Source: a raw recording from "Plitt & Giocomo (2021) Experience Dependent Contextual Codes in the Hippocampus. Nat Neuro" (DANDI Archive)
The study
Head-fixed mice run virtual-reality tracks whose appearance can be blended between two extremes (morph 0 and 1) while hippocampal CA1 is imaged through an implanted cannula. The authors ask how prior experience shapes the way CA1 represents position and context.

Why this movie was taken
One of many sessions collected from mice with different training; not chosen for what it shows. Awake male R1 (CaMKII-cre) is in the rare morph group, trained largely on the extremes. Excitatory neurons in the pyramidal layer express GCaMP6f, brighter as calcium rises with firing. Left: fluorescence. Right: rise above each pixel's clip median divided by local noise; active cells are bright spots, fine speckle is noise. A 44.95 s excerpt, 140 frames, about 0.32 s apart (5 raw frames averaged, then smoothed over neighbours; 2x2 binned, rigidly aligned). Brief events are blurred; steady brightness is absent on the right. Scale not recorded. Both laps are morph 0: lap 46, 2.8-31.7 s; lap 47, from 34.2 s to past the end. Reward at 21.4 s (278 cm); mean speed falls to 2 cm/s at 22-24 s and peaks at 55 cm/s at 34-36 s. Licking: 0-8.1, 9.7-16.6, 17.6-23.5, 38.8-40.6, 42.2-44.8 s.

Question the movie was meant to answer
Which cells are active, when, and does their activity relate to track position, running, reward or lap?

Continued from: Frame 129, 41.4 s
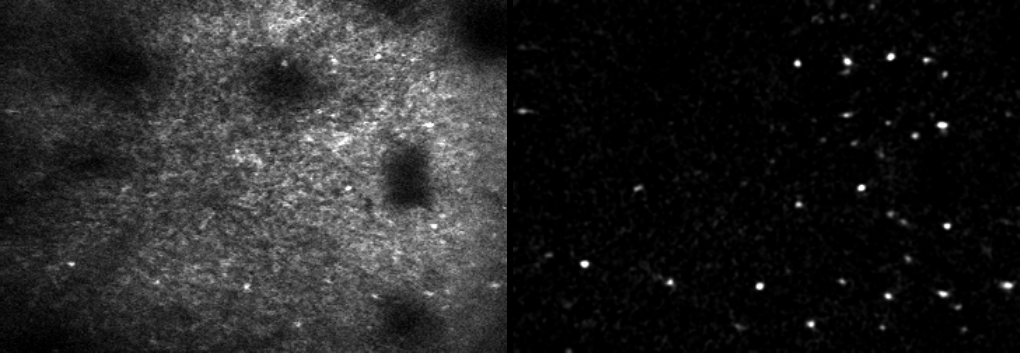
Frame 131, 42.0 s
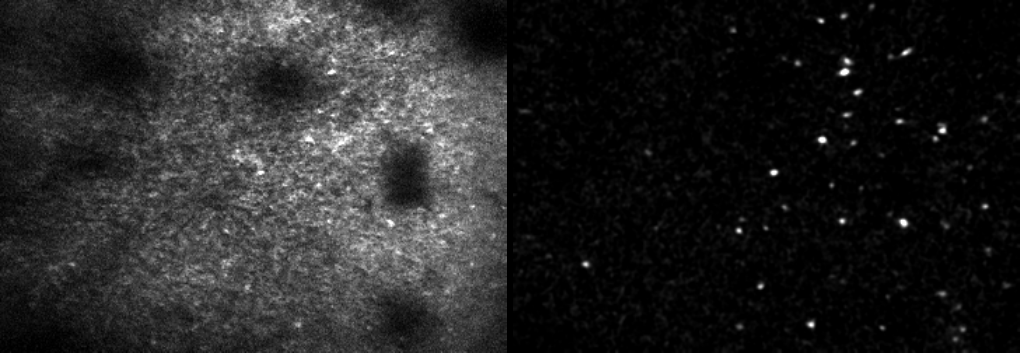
CA1 reaches the densest activity of the recording so far, with about forty cells on at 41.7 s against a usual dozen or so, near 258 cm on the approach to the site where reward came in lap 46. Speed is low and licking is paused, so neither fast running nor licking produces this peak. The texture between active cells is unchanged, which argues against a focus shift. A build-up of anticipatory activity near an expected reward is one reading; a brief shared drive is another.

Within the peak, cells still start and stop separately. Beyond the vessel-like gap's upper corner, both cells of a stacked pair are on at 41.7 s, and by 42.0 s the first has faded while the second remains strong. An upper pair beside the central patch trades dominance more slowly. With no orderly map of place in CA1 (PMC12933062), such adjacency is probably chance when so many packed cells are active.

Two cells between the central patch and the gap build in turn, and one below the gap is strong by 41.7 s. The cell beside the gap and the far-edge cell fade, and the lower-corner cell dims later. The 41.7 s rises precede the return of licking at 42.2 s, so resumed licking did not start them.

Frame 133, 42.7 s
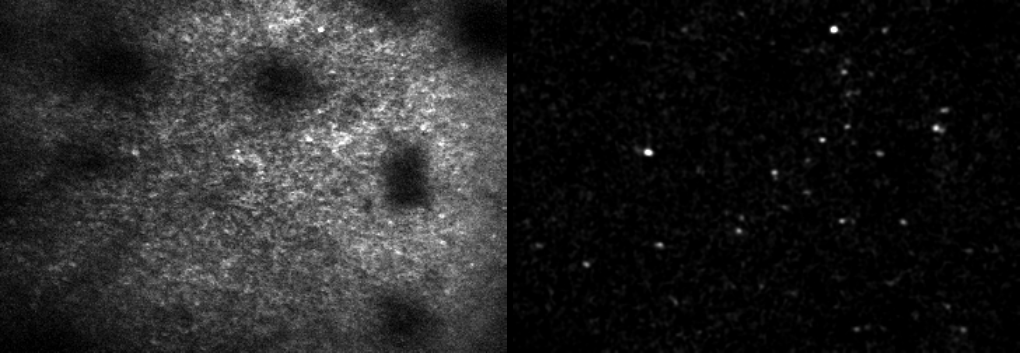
CA1 lets most of the 42.0 s set fade together while starting only a few replacements, so turnover now leaves the layer sparser. The low cell near the lower edge drops to a trace by 42.4 s. The two cells between the central patch and the gap and the one below the gap are still clear then, but weak by 42.7 s. These graded falls fit firing that ends at slightly different times, followed by calcium clearance and GCaMP6f decay.

A cell on the opposite side of the layer, barely visible at 42.0 s, is strong from 42.4 s. An upper-margin cell jumps from a trace to strong by 42.7 s, and both are bright in raw fluorescence. Beyond the gap's upper corner, a third touching neighbour takes over as the previous leader fades.

Licking resumes at 42.2 s, so it could contribute to the upper-margin rise, but the shared decline argues against lick-driven recruitment of the population. The mouse is near 273 cm, close to where lap 46 was rewarded, yet the cells that fired at that reward stay silent.

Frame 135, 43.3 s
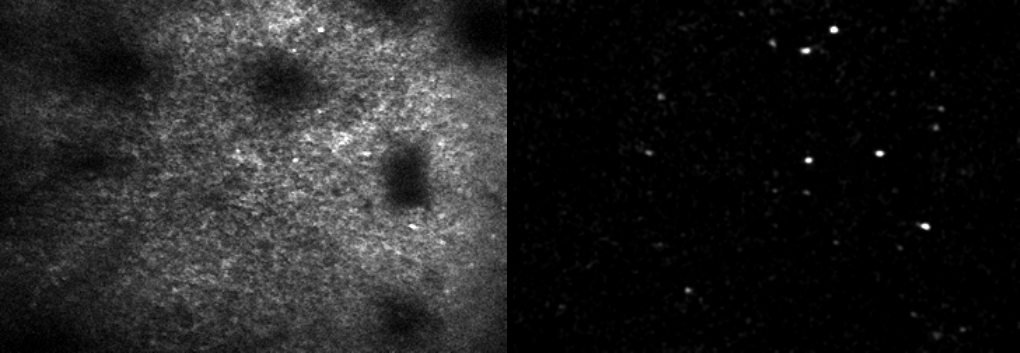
CA1 resumes handover after the sparse phase: the remaining cells fade while a few scattered neurons respond strongly, so the layer is selective rather than shutting down. The cell on the opposite side dims by 43.0 s and is a trace by 43.3 s. The leader beyond the gap's upper corner stays strong to 43.0 s, then falls, while the upper-margin cell remains strong throughout, probably still firing.

Successors start at different times. One cell bordering the gap and another between it and the central patch grow from faint at 42.7 s to strong, and an upper cell near the central patch builds over the same interval. A cell below the gap rises mainly between 43.0 and 43.3 s. All this occurs during continuous licking, so licking could contribute but does not explain the order.

The mouse crosses 278 cm, the reward position of lap 46, at about 43.0 s, but no reward is recorded here. The cells that came on at that reward do not fire. They therefore look less like stable place cells for that spot than like cells tied to the reward or the stop, although one silent pass cannot settle it, since few cells repeat anywhere.

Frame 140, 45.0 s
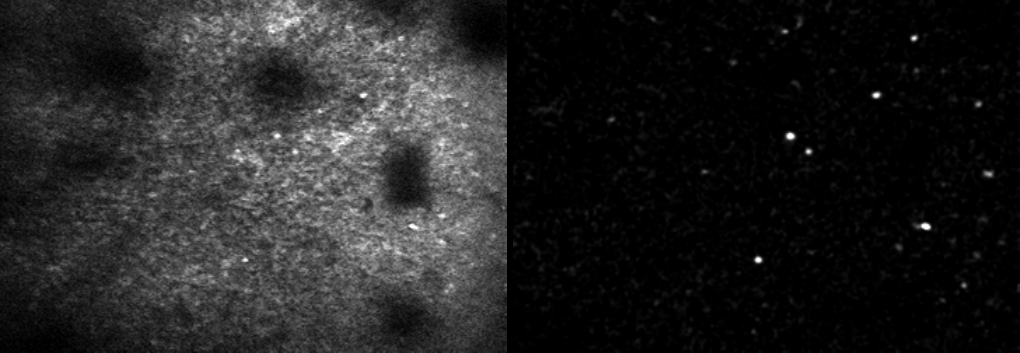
CA1 ends the excerpt still handing activity between scattered cells, while one neuron fires through several handovers. The cell below the gap stays strong throughout, so its bout outlasts its neighbours'; in lap 46 it fired near 120 cm, far from its present position beyond 278 cm, so it does not mark one place. The gap-bordering cell and the one between it and the central patch dim by 43.7 s and are traces by 44.0 s; the upper-margin cell falls fastest. An upper cell above the gap is faint at 43.7 s and strong by 44.0 s, a low cell follows by 44.3 s, and one between the patch and the gap by 44.6 s. A cell touching the faded one also rises by 44.6 s.

These rises precede the lick stop at 44.8 s and occur during continuous licking, so neither sets their order. The last two frames are nearly alike, which may partly reflect smoothing at the clip's end.

Overall, sparse turnover continued with and without licking and during both running and rest. One cell near 44.0 s, at about 295 cm, may repeat from 306 cm in lap 46, and a few others repeat near the same position. Most cells do not, so this pair of laps gives little sign of a stable place sequence.

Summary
CA1 pyramidal neurons share a dense sheet, where inhibition is known to keep most silent and excitatory input recruits a few at a time. GCaMP6f showed this sparse code as scattered firing bouts, mostly about one second long after smoothing, in about a dozen cells at once. From 0 to 14 s, spanning entry into lap 46, small sets succeeded one another with staggered onsets and decays. The layer nearly fell silent at 14.6-15.2 s, with the mouse still running near 15 cm/s, and rebounded by 15.8 s. A denser set formed at 20.0 s, and a further group came on around reward at 21.4 s, fell by 23.0 s while the mouse was almost stopped, and partly reactivated at 23.3-25.2 s. Turnover continued without licking to the lap's end and between laps. In lap 47 it went on, reached its densest at 41.7 s near 258 cm, with about forty cells on, then thinned and continued to 45.0 s.

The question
Partly. Which neurons are active and when is clear. Licking does not drive turnover, which continues without it, and the number of active cells does not follow speed. Track position was recorded every 2 s, so the laps can be compared: overall, CA1 activity at the same position is no more alike than at different positions, and none of the 52 cells active at about 247-261 cm in lap 47 was among the 46 active on the lap 46 reward approach (about 248-278 cm). The comparison does find repeats where they exist: in another mouse running faster laps of one morph 0 track, 42 of 99 bouts recurred within 25 cm, against 5 of 151 here, including two at lap entry. Those five still exceed chance (about two). One is clean, at 195 and 210 cm but 13.7 and 4.6 s after entry, so it follows position rather than elapsed time. A few cells also recur between laps or at lap start. Most activity here is therefore not shown to be stable place firing. Five reward-time cells began at 21.3-21.7 s, so reward could have started them; they stayed silent when the mouse passed that spot without recorded reward in lap 47. Context is untested because both laps are morph 0.

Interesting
First, the same track recruited largely different cells on consecutive laps, with little sign of a focus change. The mouse ran lap 46 slowly and began lap 47 fast, so attention, speed or drift of the place code could contribute; in other work, reliability falls when reward expectation is lost (PMC9636178). Two laps are too few. Compare all morph 0 laps of the session at matched speed.

Second, about a third of the cells active around reward (10 of 33) rose again during the stop or as the mouse left, against 7% on average in other windows. This resembles awake reactivation at reward sites (PMC5697915); confidence is moderate, from one stop. Record ripples and test order over many rewards.

Third, dendrites appear to light up. A far-edge neuron glowed with its radiating branches from 38.8 s, the branches leading its cell body, and stayed active for about 3 s. A curved process near the upper margin lit up for about 1.2 s, at 30.1-31.0 s. Another far-edge cell saturated the signal at 24.3 s. These could be bursts or plateau potentials, which can create place fields, although large events often do not (PMC12483510). Compare the same cells on laps before and after. Touching neighbours traded activity at 40.4-42.0 s, but no more often than chance predicts.

